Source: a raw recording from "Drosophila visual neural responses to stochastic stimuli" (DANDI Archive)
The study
The authors image neurons of the motion-detection circuit in the optic lobe of living fruit flies during visual stimulation. They alter ion channel expression in single cell types and ask how the timing of excitatory and inhibitory inputs relates to the speed tuning of motion detection.

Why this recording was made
It is one of many, from control and manipulated flies. This female carries RNAi against a nicotinic acetylcholine receptor in Mi1, an excitatory medulla input to the T4 motion detectors. Mi1 expresses GCaMP6f (brighter when calcium rises), imaged by two-photon at 930 nm. One grey panel shows fluorescence. The clip is an excerpt, raw frames 6155-6934 of 11576, with 4 averaged per frame: 195 frames over about 60 s, about 0.31 s apart, assuming 13 Hz (the series header says 3 Hz, taken to be an error). Averaging blurs fast changes. Time 0 is the clip start, not a stimulus onset; the stimulus shown is not stored. Frames appear already motion-corrected, so jumps or black margins may occur; bleaching is uncorrected. Horizontal stripes or uniform flicker are probably stray stimulus light. Contrast is fixed within the clip; scale and orientation are unknown.

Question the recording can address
Does fluorescence in the labelled Mi1 neurons change during the clip, and if so where and when?

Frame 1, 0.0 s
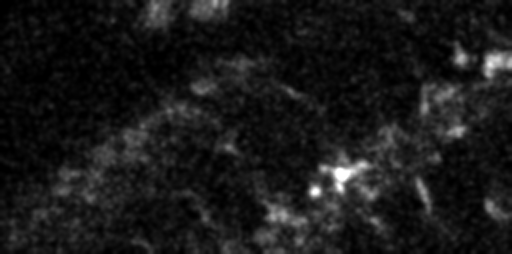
Mi1 neurons carry the brightening signal to the fly's ON motion pathway. In the normal medulla each column has one Mi1, driven largely through lamina neurons. L1 releases glutamate, which inhibits Mi1 through chloride channels (PMC6845231); when light rises, L1 hyperpolarises and releases less, so Mi1 depolarises, calcium enters, and its medulla layer 9-10 terminals excite T4 dendrites with acetylcholine. Mi1 also receives acetylcholine. L3 contacts it directly but depolarises when light falls (PMC8967382), whereas L5 is a cholinergic target of L1 (PMC7034979) and may relay its signal. The RNAi here should weaken one receptor for these inputs, which could change the size or timing of Mi1's responses. GCaMP6f reports the calcium that follows, more slowly than voltage.

At the start, the labelled processes form two rows of arbors, probably in two medulla layers, with thin neurites between them. One row is a faint curved band; the other contains a branched process, a compact round profile beside it, and patchy arbors reaching the far edge. Two soft patches outside the curved band lie where Mi1 cell bodies would be expected. The branched process and its neighbour are far brighter than the rest. They may hold more calcium, but stronger expression, a thick neurite in the focal plane, or autofluorescent material would look the same. The dim neuropil suggests low resting calcium or modest expression. Whether any column is responding can only be judged from changes over time, and those cannot be assigned to a particular stimulus.

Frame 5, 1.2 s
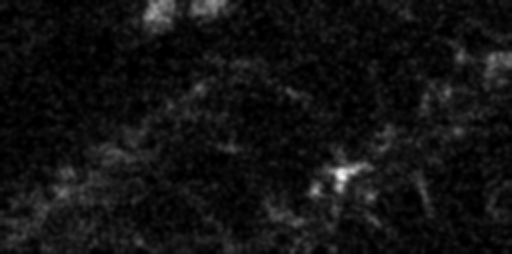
Calcium is probably falling in many Mi1 processes at once, as these neurons return toward rest after activity that began before the clip. The branched process, its round neighbour, the thin neurite nearby and the patchy neuropil around them all dim over 1.2 s, most clearly between 0.3 and 0.6 s, and they do not recover. The curved band fades less. When Mi1 repolarises, its calcium channels close, calcium is pumped out and buffered, and GCaMP6f unbinds it over a few hundred milliseconds, which fits this pace. If so, Mi1 would be releasing less acetylcholine onto T4.

The two patches beyond the curved band hold their brightness or gain slightly, which argues against bleaching or a loss of overall illumination. They may be cell bodies or other regions where calcium follows a different course. A small shift in focal depth remains possible, since fine processes change outline between frames. The branched process also dims, so fixed autofluorescence alone is a less likely explanation for it, unless focus moved.

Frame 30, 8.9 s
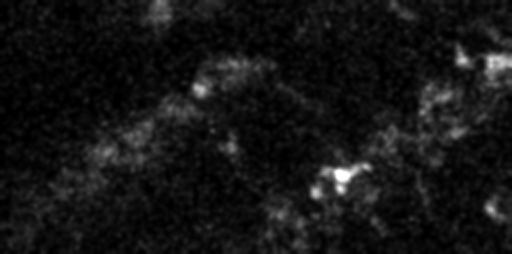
Many Mi1 neurons probably go through a calcium trough and then at least two rises, as if columns across the field were being driven together. The branched process sinks to about 4.3 s, then it and the curved band recover together from 4.6 s. The branched process flares unsteadily between 5.2 and 6.5 s, and the far-edge profiles rise with it. Most of the network falls again by 8.3 s, and the branched process, its round neighbour and the band brighten two-fold or more between 8.3 and 8.9 s. Depolarisation would open calcium channels, and clearance between bouts would let GCaMP6f dim. Shared visual input could synchronise the columns, so despite the receptor knockdown Mi1 probably still responds, though no stimulus record confirms this.

Stray light would lift the tissue outside the neuropil too, and that stays dark. The two patches beyond the curved band now part company: one fades smoothly and has largely gone by 2.5 s, while the other dims and then nearly triples by 6.5 s, in step with the arbors' first rise. Each stays in place as it does so. Two cell bodies of differently driven Mi1 neurons would behave this way, which is simpler than a focus shift, although a change in depth cannot be excluded from one plane.

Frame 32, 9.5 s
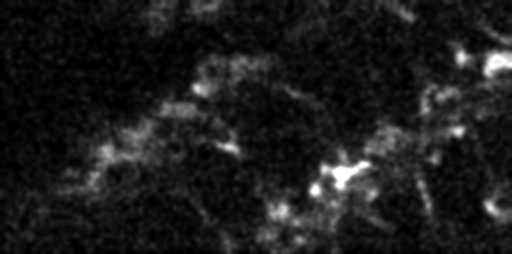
The Mi1 neurons are probably still depolarising, so the rise seen at 8.9 s grows rather than turning over. The branched process fills out and nears the display limit by 9.2 s, its round neighbour brightens with it, and the arbors below and beside them follow through 9.5 s. GCaMP6f binds calcium faster than this, so a climb lasting 0.6 s suggests that entry keeps outpacing clearance, as sustained or repeated excitation would produce. Thin neurites also stand out more. Medulla neurons such as Mi1 are thought to signal largely with graded voltage, which could open calcium channels along the trunk as well as at terminals.

The curved band shares in the response along its middle, which gains about half again over these 0.6 s, and its compact spot gains about a fifth. Its far lower end hardly changes, so the columns there are probably not excited by whatever drives the rest. The two patches beyond the band stay dim. The labelled structures keep their places and the gaps stay dark, so calcium is the likelier main cause.

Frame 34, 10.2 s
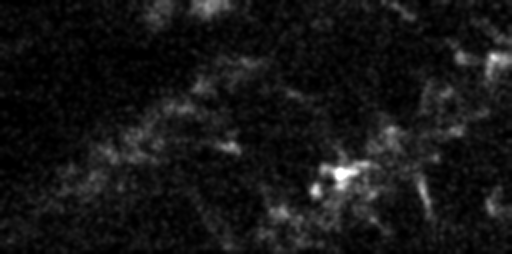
Calcium is probably falling again across most Mi1 arbors, ending the rise that filled the branched process. At 9.8 s that process is still near the display limit while parts of the curved band and the arbors at the far edge have begun to dim. By 10.2 s its branches, its round neighbour, the band and the far-edge profiles have all faded, mostly in this last step. If excitation has lapsed, repolarisation would close calcium channels, and clearance plus GCaMP6f unbinding could produce a drop this quick. Acetylcholine release onto T4 would then probably fall too.

Not everything follows at once. One thin neurite below the far-edge arbors peaks one step late, at 9.8 s, and stays bright. Of the two patches beyond the band, the one that faded after the first decline now triples within 0.6 s, while its neighbour is unchanged. A cell body could brighten late if calcium builds up or spreads there after the arbors respond. Movement into focus is the rival, but it would have to spare the patch next to it. Either way, the gain argues against bleaching or dimmer illumination.

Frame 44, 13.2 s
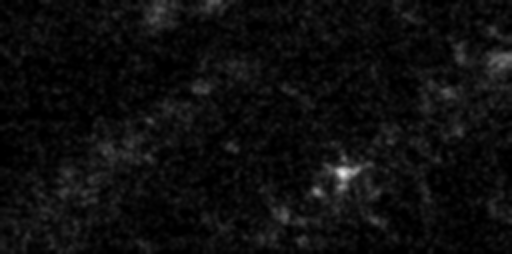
Mi1 calcium is probably continuing to fall towards a second trough, now gradually. The curved band, the arbors below the branched process and those toward the far edge lose most of their signal by 11.7 s and stay faint at 13.2 s. The thin neurite, which had outlasted the first drop, fades mainly after 10.8 s. GCaMP6f should unbind calcium well within these 3 s, so a slow decline suggests that excitation tapers or that some residual calcium entry persists, rather than one abrupt shut-off. The branched process and its round neighbour stay brightest while dimming unevenly; their brief gain at 12.0-12.3 s is not sustained, so I do not count it as a new response.

The patch beyond the band that brightened last holds until about 11.1 s and then dims, trailing the arbors down as it trailed them up. Its neighbour stays low throughout. A delayed, slower calcium signal in one cell body would fit. Bleaching alone explains the overall decline poorly, because the network recovered from its earlier trough.

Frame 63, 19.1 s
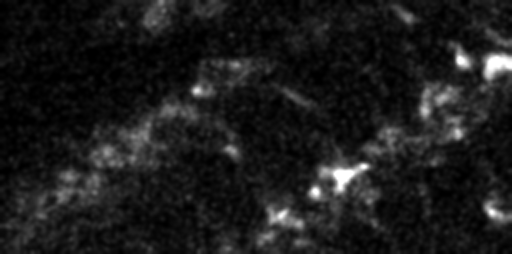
Mi1 calcium probably reaches a deeper trough, broken by a brief moderate rise, before many arbors rise together to about the level of the peak at 9.5 s. The branched process and its round neighbour fade through 15.1 s, brighten with the curved band and far-edge arbors at 16.0 s, then sink by 18.2 s until the branched process is barely distinct. By 19.1 s it is at the display limit, with the far-edge profiles and the arbors below close behind. Renewed depolarisation of many columns, probably by shared visual input, would open calcium channels faster than clearance can act. A moderate rise some 3 s ahead of a strong one repeats the sequence at 6.5 and 9.5 s.

The middle of the band is about half again as bright as at 16.0 s, while its compact spot gains about a fifth, so Mi1 compartments, or the cells sampled, may differ in calcium entry or indicator level. The near-loss of the branched process makes fixed autofluorescence an unlikely main source. Tissue outside the neuropil stays dark and the patches beyond the band change much less, against stray light or field-wide illumination.

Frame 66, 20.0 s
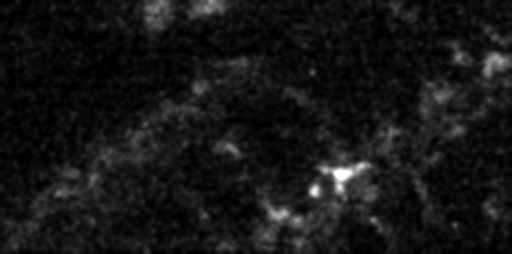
Mi1 calcium probably peaks by 19.4 s and then falls across many arbors, so this strong rise is brief. The arbors below the branched process gain by nearly a third to 19.4 s. The far-edge profiles and curved band then fade through 19.7 and 20.0 s. If excitation lapses, calcium entry should stop, and clearance plus GCaMP6f unbinding could dim the network over these 0.6 s. The branched process thins but its core stays near the display limit, which may hide part of its fall; slower calcium clearance in a thick trunk is another possibility.

The patch beyond the band that brightened after the 9.5 s peak nearly doubles again as the network dims, about 0.6 s behind the arbors, while its neighbour changes little. The thin neurite below the far-edge arbors is also brightest late, at 19.4-19.7 s. A repeat of the same delay suggests that calcium in a cell body, and perhaps in the neurite, follows activity in that cell's arbors. A repeated focus shift could imitate this, but the arbors keep their shapes and places. Bleaching or dimmer illumination would not brighten the patch.

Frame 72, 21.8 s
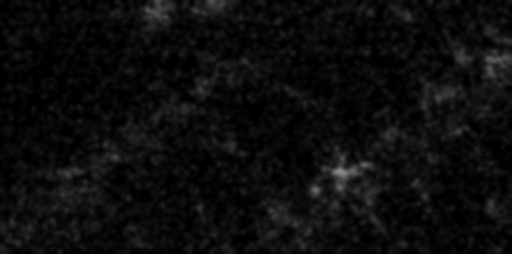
Mi1 calcium is probably draining back towards baseline, quickly in fine arbors and later in the thick core of the branched process. The ring beside the far edge and the middle of the band are nearly at baseline by 20.6 s, and the arbors below follow closely. The round neighbour is slower, and the core stays near the display limit until 20.6 s, drops at 20.9 s and, after a slight gain at 21.2 s, is dim by 21.8 s. A thick trunk has less membrane per volume, so pumps may clear it more slowly, and display clipping could exaggerate the lag. The round neighbour's slow fall hints that excitation may also last longer in this part of the field.

The patch that brightened late also fades late, over the next second or so. Similar declines near 0.5, 10 and 19.7 s, with intermediate rises at 6.5 and 16.0 s, hint at a cycle of 9.5-10 s. A repeating visual stimulus could produce this, but two cycles are too few to be sure, and recurrent brain movement is not excluded.

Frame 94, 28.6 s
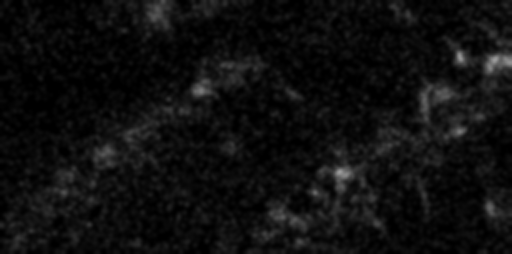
Mi1 calcium probably passes through another trough, recovers modestly, and then gives a brief rise shared by most arbors before sinking again. The network stays dim through 23.1-24.0 s. Around 24.9-25.2 s the branched process, its round neighbour and the curved band brighten together, then fade by 26.5 s; the band loses most of its gain with them. At 27.7 s the branched process more than doubles within one step, with its round neighbour, the band, the ring of arbors and the far-edge profiles, and all have dropped by 28.3 s. A short bout of excitation reaching many columns, followed by prompt clearance, would fit.

The rise at 25.2 s falls about where a cycle of 9.5-10 s predicts after those at 6.5 and 16.0 s, which strengthens the case for recurrence but not for its cause. One patch beyond the band brightens with that rise while the other stays dark. The first patch also joined the rise at 6.5 s, whereas the second followed the strong peaks, so the two probably belong to Mi1 neurons with different drive. At 28.6 s the branched process has only partly recovered.

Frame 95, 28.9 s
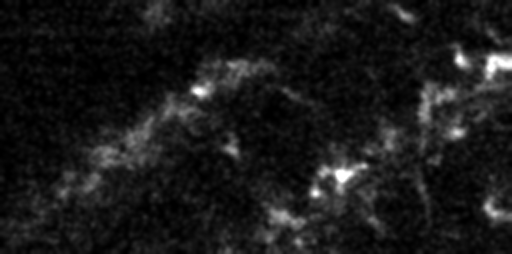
Many Mi1 neurons probably undergo a fast, shared calcium rise, much steeper and larger than the brief one at 27.7 s. Within one 0.3 s step the branched process jumps to the display limit, its round neighbour triples, the far-edge profiles reach or approach the limit, and the curved band gains along most of its length, most at one compact spot. Synchronous depolarisation would open calcium channels across columns, and GCaMP6f is fast enough to report it; acetylcholine release onto T4 would then probably rise too.

This surge follows the strong rises at 9.2 and 19.1-19.4 s by nearly the same interval, so a cycle of about 10 s is now better supported. A repeating stimulus reaching Mi1 despite the knockdown would explain it. Tissue outside the neuropil stays dark, against stray light. Both patches beyond the band stay at their earlier level as the arbors rise, and the band's far lower end gains little. The surge therefore does not reach every labelled structure at once, which also argues against a change in illumination.

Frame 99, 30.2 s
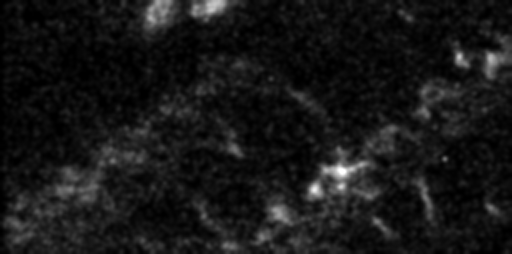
Mi1 calcium probably peaks across most arbors around 29.2-29.5 s and then falls, staggered by place. The branched process and its round neighbour stay at or near the display limit until 29.5-29.8 s and dim by 30.2 s. The far-edge profiles fade from 29.5 s, and the ring of arbors beside them, brightest at 29.2 s, has lost most of its gain by 30.2 s. Repolarisation would stop calcium entry, letting clearance and GCaMP6f unbinding dim the arbors.

The curved band fades first near its apex, where its compact spot weakens after 29.2 s, while the end farthest away gains to 29.8-30.2 s, as it outlasted the rest near 21 s. Columns excited in sequence could do this, though a tilted layer sliding through the focal plane would look similar. The two patches beyond the band climb steadily as the arbors fall, and one of them reaches its brightest so far at 30.2 s, about 1 s after the arbors. This delay has now followed three strong peaks, as expected if cell-body calcium lags the arbors. Movement tied to the same cycle is a possible but less direct explanation.

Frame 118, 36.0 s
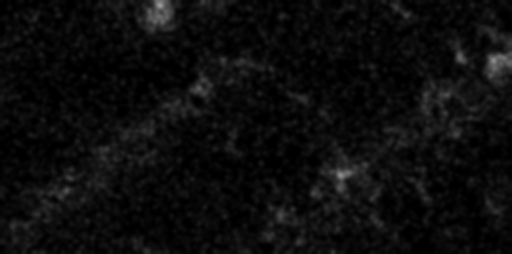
Mi1 calcium probably drains from its third strong peak into another trough, quickly at first, and then recovers in two brief bouts. The curved band, the round neighbour and the thin neurites lose much of their signal by 31.1 s, while the core of the branched process touches the display limit until 31.7 s and drops by 32.0 s, repeating the lag seen after 20 s. Slower clearance from a thick trunk remains plausible.

The branched process and its round neighbour flash briefly at 33.8 s and again at 35.4 s, when the band and the far-edge profiles gain too, and the branched process is faint again by 36.0 s. The second bout comes 10.2 s after the moderate rise of 25.2 s, so this part of the cycle also recurs.

Of the two patches beyond the band, the one that follows strong peaks fades smoothly and nearly vanishes by 34.2 s. The other dips and then regains its brightness between 34.2 and 35.7 s, along with the moderate rise. Separate calcium courses in two cell bodies fit this better than bleaching.

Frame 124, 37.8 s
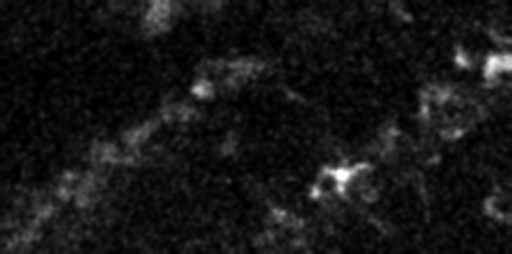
Mi1 calcium probably rises in two stages, a slow recovery followed by an abrupt but moderate shared rise. The curved band and far-edge profiles gain unevenly from 36.6 to 37.2 s, while the branched process changes little apart from a brief brighter core at 37.2 s. Between 37.5 and 37.8 s the branched process doubles, with its core at the display limit, and its compact neighbour, the far-edge profiles, the ring of arbors beside them and the band's compact spot brighten too. Weak early excitation followed by stronger depolarisation that opens more calcium channels would fit.

This rise is not of the strong class: the arbors below the branched process reach less than half their brightness at 29.2 s, and the ring only a little more than half. It resembles the brief rise at 27.7 s, which came 10.1 s earlier, so it fits the cycle. The patch that follows strong peaks stays dark, and the persistent one brightens slightly with the arbors. Tissue outside the neuropil stays dark, against stray light, and recovery this late shows that bleaching is not the main cause of the troughs.

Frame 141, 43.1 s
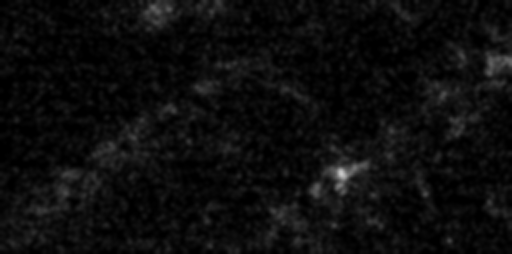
Mi1 calcium probably rises again soon after the moderate rise of 37.8 s, this time to a fourth strong peak. The branched process, its compact neighbour, the band and the far-edge profiles all dim by 38.5-38.8 s, then surge at 39.1 s. By 39.4-39.7 s the branched process saturates along its side arms and the arbors below it double in brightness. A lapse in excitation followed by renewed depolarisation would fit, since GCaMP6f can follow changes about 1 s apart. The surge begins 10.2 s after that of 28.9 s, which supports a regular cycle without showing its cause.

Most arbors then fade by 40.3-40.6 s, apart from a small second gain in the band near 40.9 s. The core of the branched process stays near the limit to 41.5 s and falls by 43.1 s, with its side arms and round neighbour also slow. This repeated lag fits slow clearance in a thick trunk or longer excitation in this column, and clipping may add to it. The patch that follows strong peaks climbs from 39.4 s and outlasts the arbors to about 41 s, as a lagging cell body would.

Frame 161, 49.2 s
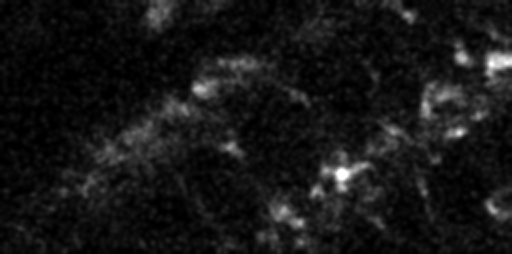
Mi1 calcium probably bottoms out, recovers partway, dips and then surges, repeating the moderate rise, dip and strong rise seen around 6.5-9.2 and 16.0-19.1 s. The branched process is barely distinct at 44.0 s. The band, ring of arbors and far-edge profiles regain signal from 44.6 s and rise in uneven pulses to 46.5-47.4 s, then most arbors fade by 48.3 s. By 49.2 s the core of the branched process reaches the display limit, the far-edge profile nears it, and the ring and the arbors below brighten. A lapse in excitation followed by synchronous depolarisation, and renewed calcium entry, would fit.

This surge starts 10.1 s after that of 39.1 s, supporting a regular cycle and a repeating stimulus that still drives Mi1 despite the knockdown. Movement remains a rival. The persistent patch beyond the band brightens from 45.2 s and is strongest at 47.7 s, during the moderate rise, and is dimmer by the surge. The band's lower end also stays low at 49.2 s, as it did at 9.5 s. This cell body and these columns may therefore be excited earlier in the cycle than the rest, perhaps because they view a different part of the scene.

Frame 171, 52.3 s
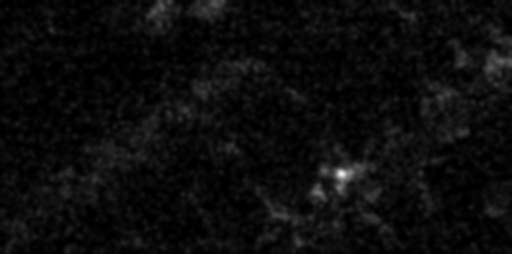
Mi1 calcium probably reaches its fifth strong peak at about 49.8 s and then drains over some 2.5 s. At that peak the side arms of the branched process, the far-edge profiles and the arbors below are near their brightest, and the arbors below hold to 50.5 s. The ring of arbors and the band's compact spot weaken by 50.2 s, and most of the network is faint by 51.4 s. The branched process again lags, staying near the display limit to 51.4 s and losing its arms by 52.3 s. Falling excitation with slower clearance from a thick trunk would fit, though clipping may exaggerate the lag.

The peak falls about 10 s after that of 39.4-39.7 s. That regularity favours a repeating stimulus. The patch that follows strong peaks re-emerges at 49.8 s, is brightest at 50.8 s and fades after the arbors, the fourth strong peak in this record that it has trailed by about 1 s or less since the one at 19.4 s. A lagging cell body explains this with no need for refocusing, although a single plane cannot rule movement out.

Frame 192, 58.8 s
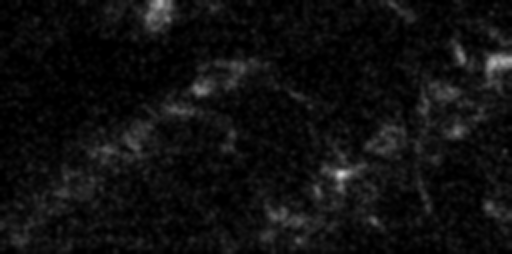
Mi1 calcium probably drains into a sixth trough and then recovers in a series of brief shared pulses. The branched process holds to 53.5 s, fades by 54.5 s and is dimmest with the rest of the network at 54.8 s. The branched process, the band with its compact spot, the ring of arbors and the far-edge profiles then brighten together at 55.1 s, again at 56.0 s and again between 56.9 and 57.8 s, with dips between. The far-edge profiles gain more in the later pulse, while the branched process reaches about the same level at 56.0 and 57.8 s. Repeated short bouts of excitation reaching many columns, with calcium cleared between them, would fit.

By 58.5 s the branched process, the band and the far-edge profiles have all dropped back, and they have regained only a little by 58.8 s. The moderate rise and dip repeat those around 46.5-48.3 s; a 10 s cycle puts the next strong surge near 59 s, not yet seen here.

The persistent patch beyond the band brightens strongly from 56.0 to 58.2 s and its neighbour stays nearly dark, as during earlier moderate rises. The two cell bodies, if that is what they are, keep their separate courses.

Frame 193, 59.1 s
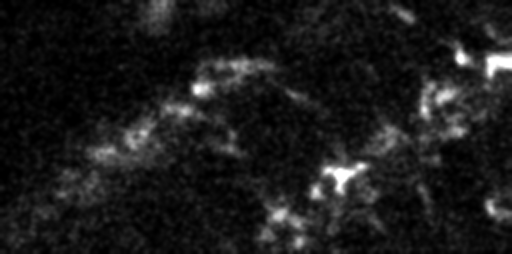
Many Mi1 neurons probably depolarise together again, giving the sixth abrupt strong calcium surge of the clip. Within 0.3 s the branched process jumps from a single bright core to saturation along its trunk and side arms. Its compact neighbour, the arbors below, the ring, the far-edge profiles and the band's compact spot all brighten two- to three-fold too. Synchronous excitation that opens calcium channels faster than clearance can act would fit, and acetylcholine release onto T4 would probably rise with it.

The surge comes 9.9 s after that of 49.2 s, as a 10 s cycle predicted, so a repeating stimulus that still drives Mi1 despite the knockdown is well supported. The neuropil between the branched process and the ring also about doubles, and fine neurites brighten rather than vanish, so most arbors in the plane share the rise. Tissue outside the neuropil stays dark, against brighter illumination.

The persistent patch beyond the band dims slightly and its neighbour gains only a little as the network surges. The band's lower end also gains less than its middle. This repeats earlier surges, so these structures probably follow their own course, though a small change in depth cannot be excluded.

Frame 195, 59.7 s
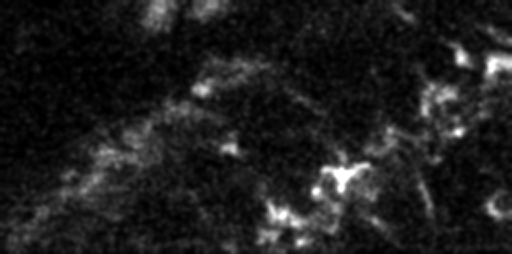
Mi1 calcium probably reaches its sixth strong peak around 59.4 s and begins to fall in some arbors while others hold. The branched process stays at the display limit throughout. The arbors below it brighten to 59.4 s, then ease slightly in their brightest spots, and the ring also softens by 59.7 s. The band fades near its apex and at its compact spot, while its far end gains by 59.4 s and holds. Continued calcium entry in some columns as excitation lapses in others would fit.

The second patch beyond the band re-emerges at 59.7 s as its neighbour brightens, the thin neurite near the ring strengthens, and the profile beneath the band remains bright. The patch is again late, as after each earlier strong peak, which suits a cell body whose calcium lags. Mi1 arbors in two control flies from the same study also brighten about every 10 s, so a repeating stimulus is the likelier source of the cycle. Movement locked to that stimulus could still add to it, and one focal plane without a calcium-insensitive marker cannot measure how much.

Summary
Mi1 passes light-increment signals to T4. When light rises, L1 releases less glutamate, Mi1 depolarises, calcium enters and acetylcholine release increases. Mi1 also receives acetylcholine, from L3, which is excited when light falls (PMC8967382), and probably from L5; the RNAi should weaken such input.

GCaMP6f signal in Mi1 arbors is falling by 0.3-0.6 s, then recurs in strong, widespread peaks near 9.5, 19.4, 29.2, 39.4-39.7, 49.8 and 59.4 s. Deep troughs separate them, for example at 14.5, 24.0, 44.0 and 54.8 s, and weaker rises come first (6.5, 16.0, 25.2, 27.7, 35.4, 37.8, 46.5 and 56.0-57.8 s). The branched process, its round neighbour, the curved band and the far-edge profiles all take part, unequally. Recovery to bright levels at 59.7 s means bleaching does not explain the troughs.

Shared excitation followed by calcium clearance fits best. The cycle is close to 10.0 s, and Mi1 arbors in two control flies and three other manipulated flies recur at about the same period, less strictly, as expected of a repeating stimulus. The labelled structures keep their places and outlines between bright and dim phases. Some movement in depth cannot be excluded. The period depends on the assumed frame rate.

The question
Largely answered. Fluorescence clearly changes in the labelled Mi1 processes: averaged over the bright structures it varies more than four-fold, from dim (54.8 s) to bright (59.4 s). The branched process, far-edge profiles, the arbors beside them and most of the band rise and fall together. The band's far lower end and the patches beyond the band change on other schedules. The steepest onsets fall at 28.6-28.9 and 58.8-59.1 s.

Tissue outside the neuropil stays dark, against stray light. The movie cannot link the peaks to a particular stimulus, nor show what the knockdown did, without stimulus records and matched controls, and it carries no calcium-insensitive marker to measure movement.

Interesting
1. The branched process falls slowly: on average its core takes about 1.5 s to lose half its peak, against 0.5 s for the far-edge profiles, ring and band. Its side arms and round neighbour, which clip less, take 1.0-1.2 s, so clipping or a thick trunk is not the whole reason; this column may be excited for longer. Moderate confidence in the lag, low in its cause. Test with unclipped traces and timed light steps.

2. One patch beyond the band brightens 0.6-1.2 s after every strong peak, like a delayed, smoothed copy of nearby arbors; its neighbour instead joins the weaker rises and the band's lower end. They are probably cell bodies of two Mi1 neurons with different drive. Moderate confidence, since cell bodies in the control flies lag little and depth movement could imitate a delay. Test with volumetric imaging, a red marker in Mi1 and tracing each cell body to its arbor.

3. The band's lower end barely follows the 10 s cycle that dominates the rest of the field (9.5 and 49.2 s). Its columns may view a different part of the scene. Low confidence, since the signal there is weak. Test by mapping receptive fields, in knockdown and control flies.

